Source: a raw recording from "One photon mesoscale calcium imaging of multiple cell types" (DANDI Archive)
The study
The collection holds widefield calcium recordings of mouse dorsal cortex with GCaMP6 in one class of neuron: excitatory cells (awake or anaesthetised), or PV, SOM or VIP inhibitory interneurons (awake), so that cortex-wide activity can be compared across brain states and cell types.

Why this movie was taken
It is one recording of many, not chosen for its content, and may be uneventful. GCaMP6 is in parvalbumin (PV) interneurons and brightens with calcium; the signal is pooled and single cells are not resolved. Both hemispheres are seen from above, front at the top. Left: raw fluorescence at 470 nm, vessels dark. Right: 470 nm dF/F minus 395 nm (reference) dF/F, each against the pixel's median in this clip; black -6.4%, white +14.7%, so mid-dark grey is no change. Vessel-shaped changes and flicker outside the brain are residual blood or movement signals. No stimulus or behaviour is recorded. 200 frames, each averaging 3 raw frames taken at 10 Hz (about 0.3 s), cover 0 to 59.7 s of a longer run. No motion or bleaching correction; scale not reliable; picture may be mirrored.

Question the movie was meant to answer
How does pooled PV-interneuron calcium vary over time and across the dorsal cortex of an awake mouse, and how do the two hemispheres compare?

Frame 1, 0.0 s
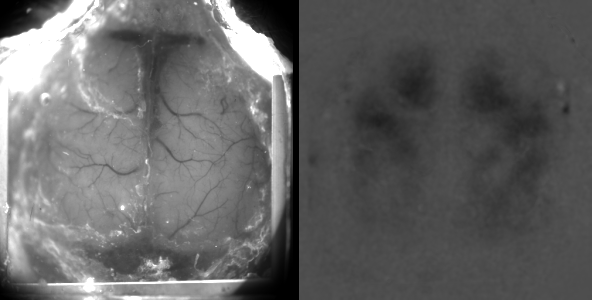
The dorsal cortex of an awake mouse is filmed through both hemispheres, from frontal motor areas, through somatosensory cortex, to visual and retrosplenial cortex at the back, with the midline sinus between them. The reporter sits in PV interneurons, mostly fast-spiking basket cells that inhibit pyramidal cells around the soma. In other work they are driven by the same thalamic and local excitatory inputs as their neighbours and fire within milliseconds, so inhibition rises alongside excitation and limits it. Pooled GCaMP6 follows that firing slowly, and each area's signal blends many cell bodies and their processes. The recording asks when PV populations become active, where, and whether the hemispheres act together.

At the start, PV calcium is below its clip median in paired frontal patches, probably motor cortex, and in lateral patches, probably somatosensory cortex, while the midline and much of the posterior cortex lie near the median. The dips are roughly mirrored, though their shapes differ, which suggests shared bilateral drive, through callosal or common subcortical input. They are broad and do not follow the vessels, so a lull in PV activity is the likelier reading, although residual blood signal could contribute. One frame cannot show whether this lull is falling, steady or ending.

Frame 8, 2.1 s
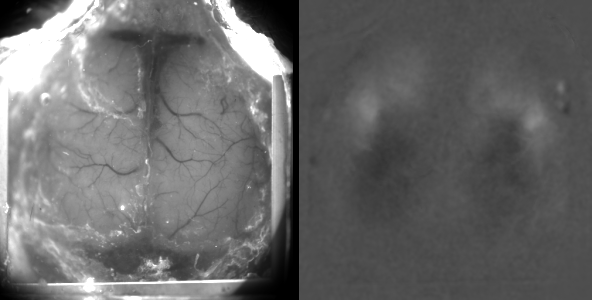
PV interneurons in the front of both hemispheres switch from a lull to activity within about a second. The lull holds until 1.2 s, spreading backward through lateral cortex, while calcium along the midline stays near or slightly above the median. At 1.5 s calcium rises almost everywhere, including retrosplenial cortex beside the midline: frontal cortex climbs from about 3% below its median to within 1%, and central cortex from about 2.5% below to within 1%. From 1.8 s the areas part. Calcium goes on rising in frontal cortex and in a compact anterolateral focus on each side, probably motor cortex and the face or forelimb somatosensory area. One focus is clearer at first; by 2.1 s both reach 3-4% above the median.

A shared input probably lifted the whole cortex, and thalamic and local excitation then recruited the frontal cells further, perhaps as the animal began a facial or forelimb movement, which is not recorded. The rapid, focal onset fits calcium better than slow blood changes. More medial and posterior territory, probably somatosensory and parietal cortex, stays about 1% below its median, so the continued recruitment is regional. Raw fluorescence there is at or slightly above its own median, so the blood reference may account for that low area.

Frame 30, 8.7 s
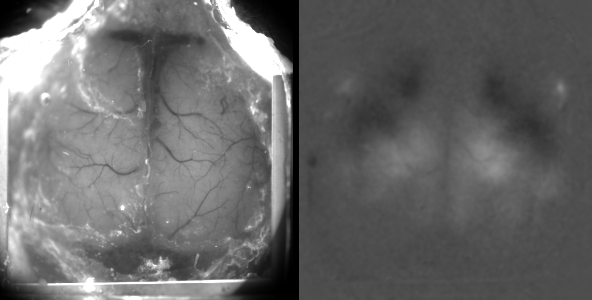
PV interneurons switch which part of cortex is active, in both hemispheres together. The central lull, probably in limb and trunk somatosensory cortex and neighbouring motor and parietal areas, deepens to about 3% by 3.3-3.6 s and lasts in shrinking form through 7.5 s, while frontal and anterolateral populations stay intermittently active, peaking at about 5% anterolaterally at 4.8 s. Small paired posterior patches, perhaps parietal or visual, rise by 7.2-7.5 s. The switch then comes within one 0.3 s frame: at 7.8 s central calcium jumps from about 1.5% below the median to nearly 2% above it. Frontal and anterolateral areas fall below theirs by 8.4 s, as the central rise slackens. A second central surge at 8.7 s, reaching 3-5%, completes the inversion and spreads weakly toward retrosplenial cortex.

The lull's deepening and persistence make slow GCaMP decay a poor explanation for it. Excitatory drive probably shifted between networks, perhaps as a movement ended or body state changed, taking local inhibition with it. Because the central cells rise before the frontal cells fall below their median, this is a handover with overlap. The near-mirror pattern suggests callosal or shared subcortical coordination, although one hemisphere's focus is stronger. Faint vessel outlines within it show that residual blood signal or masking by vessels contributes, but the broad patches do not follow vessels.

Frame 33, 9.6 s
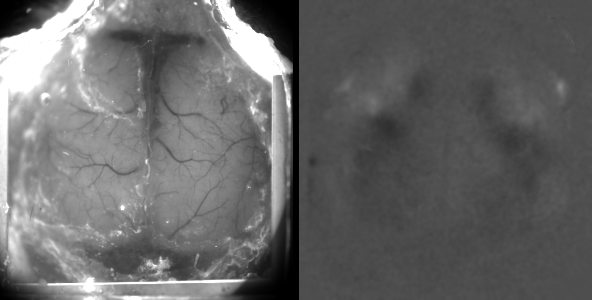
PV interneurons in medial somatosensory-parietal cortex fall quiet, and the pattern swings back toward the front within a second. Their calcium drops on both sides by 9.0 s and is near the median by 9.6 s, with the stronger hemisphere's focus lasting slightly longer. This was therefore a brief bout. A fall over several hundred milliseconds is close to GCaMP6's own decay, so firing may have stopped more abruptly than the signal shows.

Anterolateral frontal populations meanwhile recover from their lull and rise modestly above the median by 9.3–9.6 s, forming a compact focus on one side and a broader patch on the other. Just medial and posterior to them, in paired patches probably at the motor-somatosensory border, the corrected signal stays almost 2% low, but raw fluorescence there is at or just above its median. A broad fall in blood volume could produce that difference, so these patches need not be silenced. The new frontal focus is bright in the raw signal too, so returning frontal input, perhaps with a new movement, remains the likely cause there.

The faint vessel outlines fade with the medial activity, so they may partly be vessels masking the tissue signal rather than a separate blood response.

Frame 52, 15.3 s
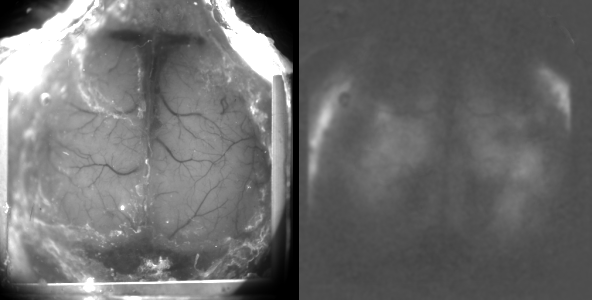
PV interneurons swing twice more into the frontal pattern, then central areas take over. By 10.5 s anterolateral frontal calcium is high while medial somatosensory-parietal populations read about 2.5% below the median; raw fluorescence there is down less than 1%, so the blood reference accounts for most of that dip. Small lateral and posterior patches join by 11.1 s. Both territories are near the median by 11.7 s, the central areas dip again at 12.0-12.3 s, and frontal activity returns by 13.5 s and lasts through 15.0 s. At 15.3 s the central areas switch on together on both sides, reaching about 3% within one frame, while frontal activity fades to about 1%. Such repeated alternation suggests two networks that trade excitatory drive, with local inhibition following each, rather than one wave spreading across cortex.

The central patches are bilateral but not identical: one hemisphere has a compact plateau, the other a more lateral focus reaching back toward visual cortex. Bright crescents appear with them along the preparation's outer edges and probably reflect movement or light changes, not PV activity. The animal may therefore have moved, engaging limb and trunk areas. Movement or blood signal could inflate the central rise, although it does not simply follow vessels.

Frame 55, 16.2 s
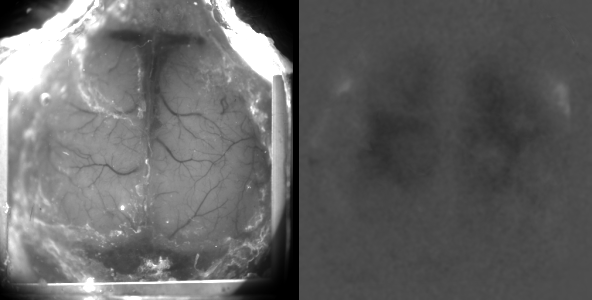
PV interneurons in central cortex end their bout and drop into a lull that also takes in frontal cortex on both sides. The active patches hold until 15.6 s, shrink to weak cores in medial somatosensory-parietal cortex by 15.9 s, with the branch toward visual cortex already fading, and lie about 1% below the median by 16.2 s. The midline and posterior cortex stay near the median.

Frontal populations do not rise as central ones fall but sink from about 1% above the median to about 1.5% below it, so the strict trading between two networks I suggested earlier is too simple: both can lose drive together. A shared thalamic or neuromodulatory change, perhaps as a movement ended, would explain this. A dip of this size means that these cells are firing below their usual rate, not that they have stopped. Blood inflow is a weak explanation, because raw fluorescence falls as well while the reference changes much less. The edge crescents fade too but outlast the central activity, so movement alone does not set the cortical pattern.

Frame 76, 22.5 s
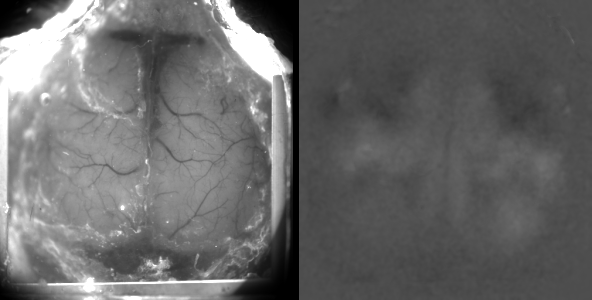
PV interneurons leave the shared lull with a short medial bout, then cycle through the opposed patterns again. At 16.8-17.1 s both medial cores rise 1-2% above the median while frontal cortex stays low, and an edge crescent flares at 17.1 s, so a movement may have accompanied it. Through 17.4-18.6 s the corrected signal reads low in paired frontal and then central patches. Raw fluorescence in the cores, however, is at or above its median, and frontal raw dips are about half as deep, so reduced blood absorption probably creates much of this second lull. Medial populations rise weakly at 19.2 s and fall by 20.1-20.4 s as small anterolateral foci come and go. Frontal activity strengthens by 21.3-21.6 s, the central lull is deepest at 21.9 s, and by 22.5 s both have reversed.

The rise at 22.5 s lies in lateral bands, probably somatosensory cortex, with a separate posterior patch, probably visual, clearer in one hemisphere. Opposition therefore recurs but is not obligatory, and its active partner varies. Callosal or shared thalamic input probably keeps the sides together, while local sensory drive could add the one-sided patch. The reversal within 0.6 s favours changing neuronal drive over slow blood flow, although a dark midline vessel shows that some vascular signal remains.

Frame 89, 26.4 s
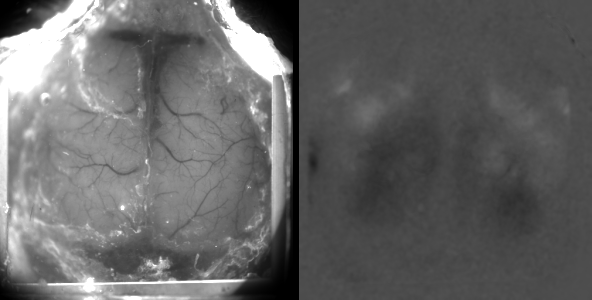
PV interneurons swing back to the frontal pattern, unevenly between the hemispheres, then fire a brief, compact bout in medial cortex without frontal activity first shutting off. The lateral bands fade by 23.1 s, lasting longer on one side. At 23.4 s frontal and anterolateral calcium rises first in that hemisphere; by 23.7 s arcs are active on both sides, but the central lull is clear mainly in the other. They narrow to anterolateral foci by 24.6–25.2 s as the lull fills in. From 25.2-25.5 s paired medial foci, probably limb or trunk somatosensory cortex, rise while the anterolateral foci persist. Opposition is therefore not fixed: two territories can be driven together.

The medial foci sit at mirrored sites, but by 25.8 s one reaches about 4% and the other about 1%. Probably one hemisphere received stronger sensory or motor-related input, with a weaker callosal or shared thalamic echo opposite. Edge signals only drift slowly here and would not explain such compact, second-long foci.

By 26.4 s the bout has collapsed to a faint one-sided remnant, perhaps GCaMP decay. The surrounding lull now extends posteriorly, probably into parietal or visual cortex, while the frontal arcs, which never left, persist.

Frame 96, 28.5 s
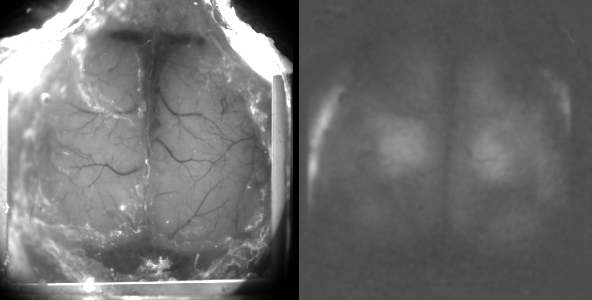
PV interneurons in medial cortex first fall further silent, then are recruited on both sides within about 0.6 s. Their lull deepens into paired patches by 27.0 s and is still strong at 27.9 s, while anterolateral populations stay active. By 28.2 s calcium climbs in the medial cores, leaving a quiet posterior rim. By 28.5 s both cores, probably limb or trunk somatosensory cortex, are strongly active, with weaker rises in medial frontal and posterior cortex.

This time the two foci nearly match, and the hemisphere that was weaker at 25.8 s leads slightly, so that earlier imbalance probably reflected changing input rather than fixed differences in reporter expression. A strong shared thalamic or sensory volley, perhaps at movement onset, would explain such synchronous recruitment.

Bright edge crescents return at 28.5 s, as at 15.3 s, supporting movement. They follow the first cortical rise, but movement could still inflate the widespread weaker increase; the compact foci are harder to explain that way.

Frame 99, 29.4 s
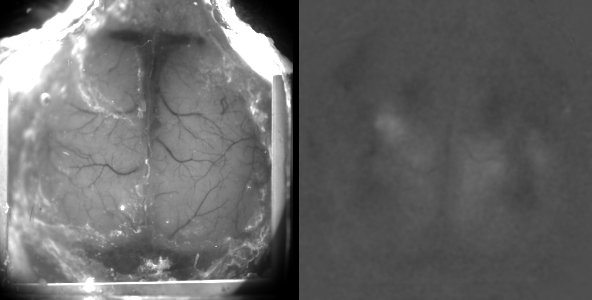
PV interneurons end the synchronous medial bout, and a smaller population is newly recruited in one hemisphere. Both medial cores fall from about 5% at 28.5 s to 4% at 28.8 s, 2.5-3% at 29.1 s and 1-2% at 29.4 s, leaving weak plateaus; the one in the other hemisphere is clearer and reaches back toward retrosplenial cortex. The fall is compatible with most firing stopping soon after 28.5 s, followed by GCaMP decay.

As one core fades, a compact focus just anterolateral to it brightens from 29.1 to 29.4 s. Its rise rules out simple decay and suggests new input, perhaps to forelimb somatosensory cortex. The opposite hemisphere has only a weaker, more lateral patch, not a clear mirror partner, so local or one-sided sensory drive probably now outweighs the shared volley. Medial frontal areas dip slightly on both sides.

The edge crescents weaken to about a third by 28.8 s and largely vanish by 29.1 s, and the weaker widespread rise falls with them, while the cores outlast both. Movement thus probably inflated that background, but does not explain the cores.

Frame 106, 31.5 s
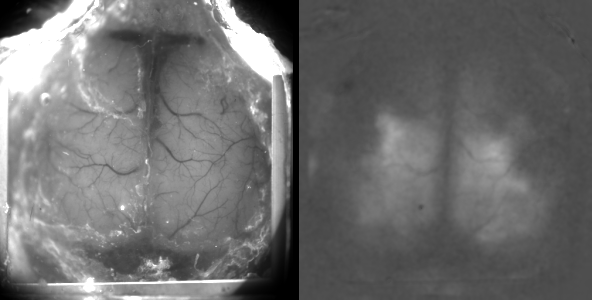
PV interneurons in one hemisphere keep firing at the one-sided focus, while broad posterior and medial populations on both sides are recruited in two steps. The remaining medial plateau fades by 30.0 s, but the focus, probably forelimb somatosensory cortex, climbs to about 5% at 30.3-30.6 s and extends backward, then eases to about 4% by 31.2 s. The mirror site stays within about 1% of its median through most of this time. Lasting about 2 s, with a rise in the middle, the focus must reflect continuing local or one-sided sensory drive rather than GCaMP decay.

From 30.3 s calcium rises bilaterally in medial and posterior cortex, probably somatosensory, visual, parietal and retrosplenial, peaks at 30.6 s and subsides through 31.2 s. At 31.5 s a stronger rise engages the medial somatosensory cores and posterior cortex together within one frame. It merges with the focus on one side; on the other it reaches laterally, and the core there already matches the focus in strength. Such breadth suggests a shared thalamic or arousal-related drive, perhaps with movement, added to the local input.

Faint edge changes accompany this last rise, so movement may inflate it. The dark midline and vessels probably mask tissue signal rather than show silenced cells.

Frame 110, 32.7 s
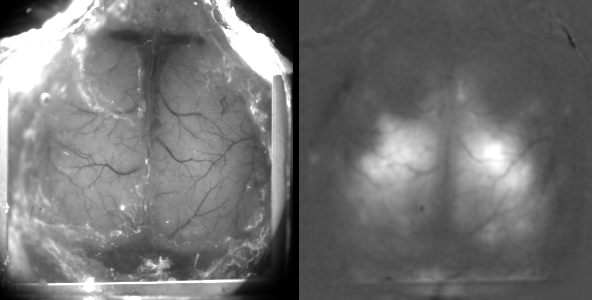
PV interneurons in somatosensory-parietal cortex build a strong, sustained bilateral bout, and the dominant side switches. By 31.8 s a compact medial core, probably limb somatosensory cortex, rises sharply to about 12% in the hemisphere opposite the earlier one-sided focus. That focus merges into a broader plateau, whose strongest activity has moved backward by 32.1 s into the medial core of its own hemisphere. Posterior activity, probably visual or parietal, slackens at 32.1 s and recovers by 32.7 s, as lateral populations join the cores on both sides.

Continued growth for over a second means that PV cells are still being driven, although slow GCaMP summation probably smooths separate volleys. Sustained limb movement, with thalamic and local excitation recruiting inhibition across the body map, would explain this; in visual cortex of other mice, running strongly activates PV cells even in darkness (PMC5030095). Medial frontal cortex rises weakly by 32.7 s, while anterolateral frontal cortex stays quiet, so this is not a uniform arousal response.

Blood volume probably rises with the bout, because vessel outlines sharpen and the reference falls by about 3% in the cores. Its subtraction adds roughly a quarter to a third of the corrected rise, but raw fluorescence still climbs 8-10%, so calcium dominates.

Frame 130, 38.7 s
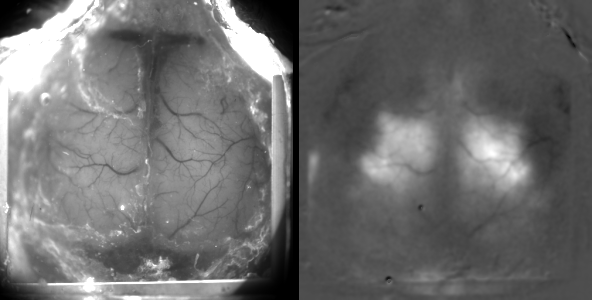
PV interneurons in medial somatosensory-parietal cortex stay active on both sides throughout these six seconds, unlike the earlier one-second bouts. Calcium in the medial cores is 12-14% above the median near 33.6 s, slackens to 8-9% at 35.1 s, surges again from 36.6 to 37.8 s and eases by 38.7 s. GCaMP decay cannot sustain or renew such a signal, so the cells are probably driven repeatedly, perhaps by limb and trunk input during walking or grooming, with inhibition tracking local excitation.

Activity settles into a medial core and a posterolateral focus on each side, probably different parts of the body map, the outer one perhaps trunk or whisker cortex. One hemisphere's core is stronger throughout, yet the other hemisphere's posterolateral focus is, and that focus holds near 10% at 35.1 s while its core slackens. The two zones therefore receive partly separate input. Posterior cortex, probably visual, fades by 34.8 s, regains most of its earlier level at 35.7-36.6 s and is near the median by 38.7 s. Anterolateral frontal areas join weakly, rising 2-3% near 33.6 s and again near 37.2 s, before dipping on one side by 38.7 s.

Edge signals are strong at 33.6-34.8 s but weak at 36.6 s, so movement artefact does not explain the second surge. Raw fluorescence still rises 8-12% at the peaks, so blood correction shapes the size but does not create the bout.

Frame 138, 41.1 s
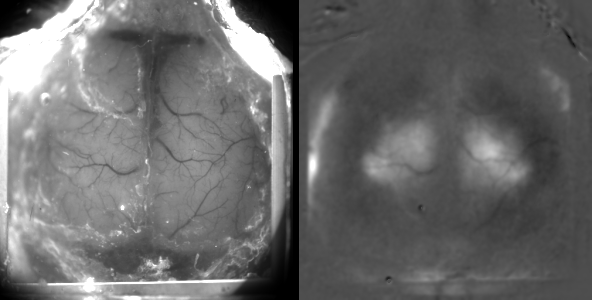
PV interneurons in the somatosensory-parietal bout lose drive gradually instead of shutting off. Calcium holds near its 38.7 s level through 39.9 s, then weakens on both sides through 40.2-40.8 s, but remains clearly above the median at 41.1 s. Earlier bouts collapsed within about 0.6 s, so this slower decline is hard to explain by GCaMP decay alone; the cells are probably still firing at a lower rate, as limb and trunk input eases.

The medial core and posterolateral focus persist on each side, but they weaken unevenly. In the less active hemisphere the core has faded below the focus by 39.9 s, while the opposite core stays strong, suggesting that subregions receive partly separate input. Frontal and lateral populations dip below the median by 41.1 s, so waning central activity does not release the frontal pattern.

A brief tissue shift at 39.0 s barely alters the foci, and edge crescents strengthen at 40.8-41.1 s as they fade, which further separates movement artefact from this central signal.

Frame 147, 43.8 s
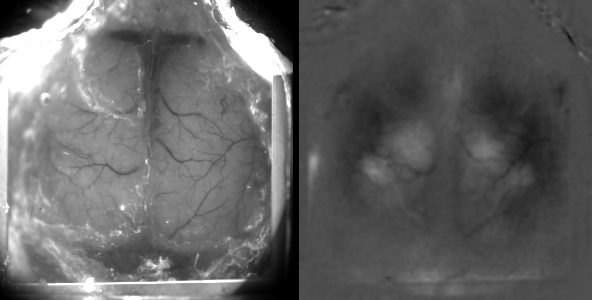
PV interneurons in somatosensory-parietal cortex are driven once more, then lose most of that drive on both sides. The decline up to 41.1 s turns out to be a trough within the bout. After dipping further to about 5% at 41.4-41.7 s, core calcium climbs from 42.0 s and peaks at 42.3 s at 7-9%, while the edge crescents fade, so movement artefact does not explain the rise. The medial cores now nearly match, and the posterolateral focus opposite the previously dominant core becomes strongest, again suggesting partly separate inputs, perhaps to different parts of the body map. Frontal strips beside the midline join weakly at 42.6-42.9 s, possibly reflecting motor engagement.

Calcium falls from 42.6 s, leaving weak, separate cores and foci by 43.8 s, while lateral and frontal populations sink 2-3% below the median. Ongoing excitation has probably withdrawn broadly, lowering baseline PV firing there; raw fluorescence is just as low, and the reference changes little, so blood explains little of that surround. In the cores the reverse holds. Raw fluorescence is already below its median by 43.8 s, and the remaining 1-2% appears only after correcting for a reference 4-5% low, so how active these cells still are is uncertain.

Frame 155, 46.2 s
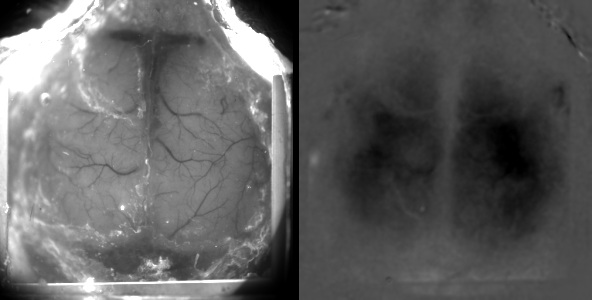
PV interneurons in medial somatosensory-parietal cortex fire a last weak burst, then fall quiet as a deep lull takes in most of both hemispheres. Core calcium rises again to 3-4% at 44.4 s, holds near 2.6% through 45.0 s and has halved by 45.3 s. The rebound at 44.1-44.4 s also appears in raw fluorescence, so renewed drive, not only GCaMP decay, continues, although its level above the median depends on the blood correction. The posterolateral foci diverge: one peaks at 44.1 s and fades by 45.0 s while its partner strengthens to 45.0 s and lasts weakly to 45.3 s, suggesting separate inputs to the two sides.

By 45.9 s both cores have collapsed, and by 46.2 s calcium is well below the median from frontal to posterior cortex, lowest in lateral somatosensory cortex on the side where the focus lasted longer. Such breadth suggests withdrawal of shared thalamic or arousal-related drive, perhaps as movement stopped, with baseline PV firing falling. Raw fluorescence in the cores is 5-9% low while the reference is only 2-4% low and already recovering, so delayed blood inflow is unlikely to be the main cause. The midline and some vessels now look lighter than tissue, probably because they contain little reporter and change less.

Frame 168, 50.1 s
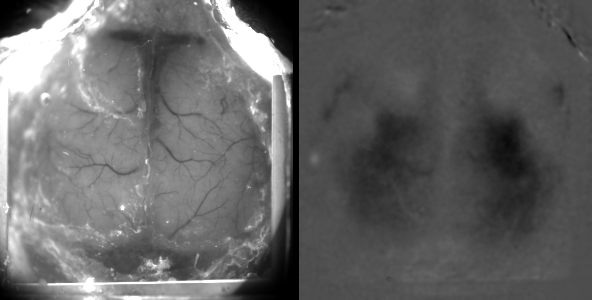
PV interneurons across most of both hemispheres stay quiet for about 3 s, then regain activity from the front backward. The lull eases at 46.5 s and deepens again through 47.4–48.0 s. Frontal cortex, including paired medial frontal patches, reaches its lowest at 48.3 s and somatosensory cortex at 48.9 s. The largely absent edge signals fit a still animal. In frontal and anterolateral cortex raw fluorescence falls with the second deepening, which suggests renewed withdrawal of shared thalamic or arousal-related drive. In the somatosensory cores much of it instead comes from the blood reference returning toward its median, nearly all of it on the side with the deeper lull, so firing there may have changed less than the map suggests.

Medial frontal calcium recovers partly by 49.5 s and reaches the median by 49.8-50.1 s, when medial posterior cortex is also near it. The raw signal climbs too, and the reference hardly moves in so short a time, which favours renewed neuronal drive over blood clearance. Somatosensory patches recover partly but remain low on both sides, deepest in the hemisphere whose posterolateral focus lasted longer, perhaps because limb input is still absent there.

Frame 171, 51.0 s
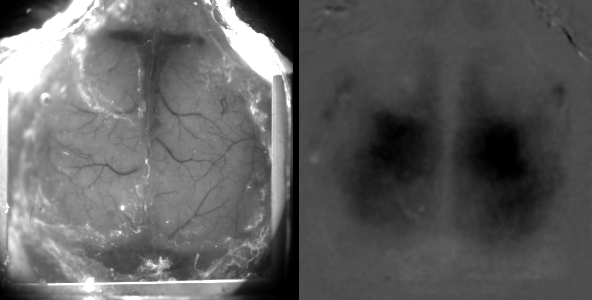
PV interneurons in medial somatosensory cortex, probably its limb and trunk areas, lose drive again on both sides, so the return of activity I described from the front backward did not carry on into these areas. Calcium there slips slightly by 50.4 s, then falls quickly through 50.7-51.0 s. The deepest zones become compact and spread toward the midline, roughly matching the medial cores of the long bout. Medial frontal strips and anterolateral patches dip by about 2% as well, while the frontal cortex between them stays within 1% of the median.

That further drop means some firing had remained at 50.1 s. Thalamic and local excitation has probably been withdrawn from both hemispheres together; inhibition of PV cells by other interneurons is possible but untested here. A new fall over about 0.6 s, nearly 5 s after the bout ended, is hard to explain by GCaMP decay or delayed blood inflow: raw fluorescence in the cores falls about 4% while the reference falls only about 1%. One core remains lower, reaching the display floor, so its true depth is uncertain.

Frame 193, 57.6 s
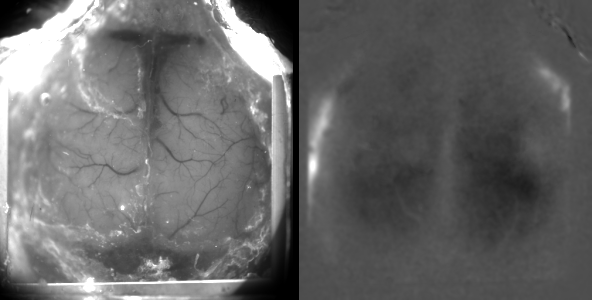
PV interneurons in somatosensory-parietal cortex stay quiet on both sides for over 5 s more, then regain much of their activity by 57.6 s. The lull first deepens to 51.3-51.9 s, then shifts backward and laterally by 52.2-53.1 s as the former medial cores partly recover, so neighbouring body-map areas probably lose and regain excitation separately. Frontal activity returns around this lull: compact anterolateral foci appear on both sides and reach about 2% at 53.4-54.0 s, repeating the early pattern of frontal drive with central quiet. They fade by 54.6 s as central calcium rises partly, best at 54.6-54.9 s. Central calcium falls again by 55.5 s, when frontal populations join the dip, and stays low at 56.4 s while frontal cortex recovers, mainly on one side.

By 57.6 s the medial cores are much nearer the median, leaving a shallower posterior lull, deeper and more lateral in one hemisphere. Frontal cortex remains slightly low, so this is release from a lull, not a new bout.

Both central recoveries coincide with bright edge crescents. Renewed movement probably restores thalamic and local drive, although movement artefact could inflate the rise. Such reversals argue against delayed blood inflow or uncorrected bleaching as the sole cause of the long lull.

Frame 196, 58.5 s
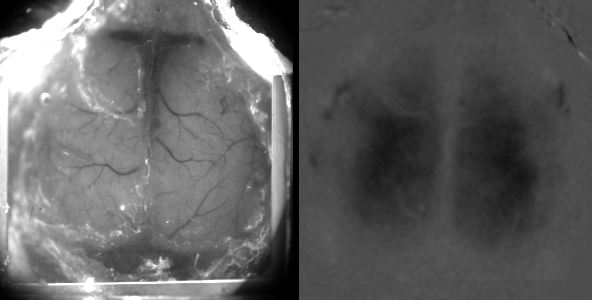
PV interneurons in somatosensory cortex lose their brief recovery and drop back into the lull on both sides, so the return I described at 57.6 s was transient. Calcium falls by 57.9 s in the anterior part of this territory and in medial frontal cortex, then sinks further in somatosensory cortex through 58.5 s. The lull thus reclaims the medial cores and limb areas that had come nearest the median. The hemisphere that was less depressed catches up, making the two sides nearly mirrored, while the midline and outer cortex stay closer to the median.

Thalamic and local excitation was probably withdrawn from both sides together as a short movement ended, with GCaMP decay smoothing the fall. The edge crescents fade sharply by 57.9 s and are essentially gone by 58.2 s, so movement artefact may have inflated the recovery. Central calcium keeps falling afterwards, which artefact alone does not explain, although a blood contribution remains possible.

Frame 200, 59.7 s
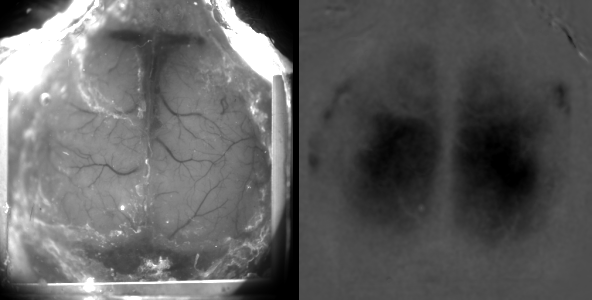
PV interneurons in somatosensory cortex keep losing activity on both sides, and the clip ends with them in one of its deepest lulls. Calcium falls steadily from 58.8 to 59.7 s, and the medial cores sink with the more lateral areas. Medial frontal populations dip slightly by 58.8-59.1 s, then ease back toward the median, leaving a sharper border near the motor-somatosensory boundary. Drive is probably being withdrawn mainly from limb and trunk areas, while frontal input partly recovers without producing a bout.

The near symmetry at 58.5 s does not last: one hemisphere's lateral core reaches the display floor by 59.4-59.7 s, so shared withdrawal is again combined with side-specific differences in input or blood signal.

Bright edge crescents stay absent, which fits a still animal. This gradual fall, slower than earlier collapses, could combine lower firing, GCaMP decay and residual blood signal; uniform bleaching would not produce such a regional pattern.

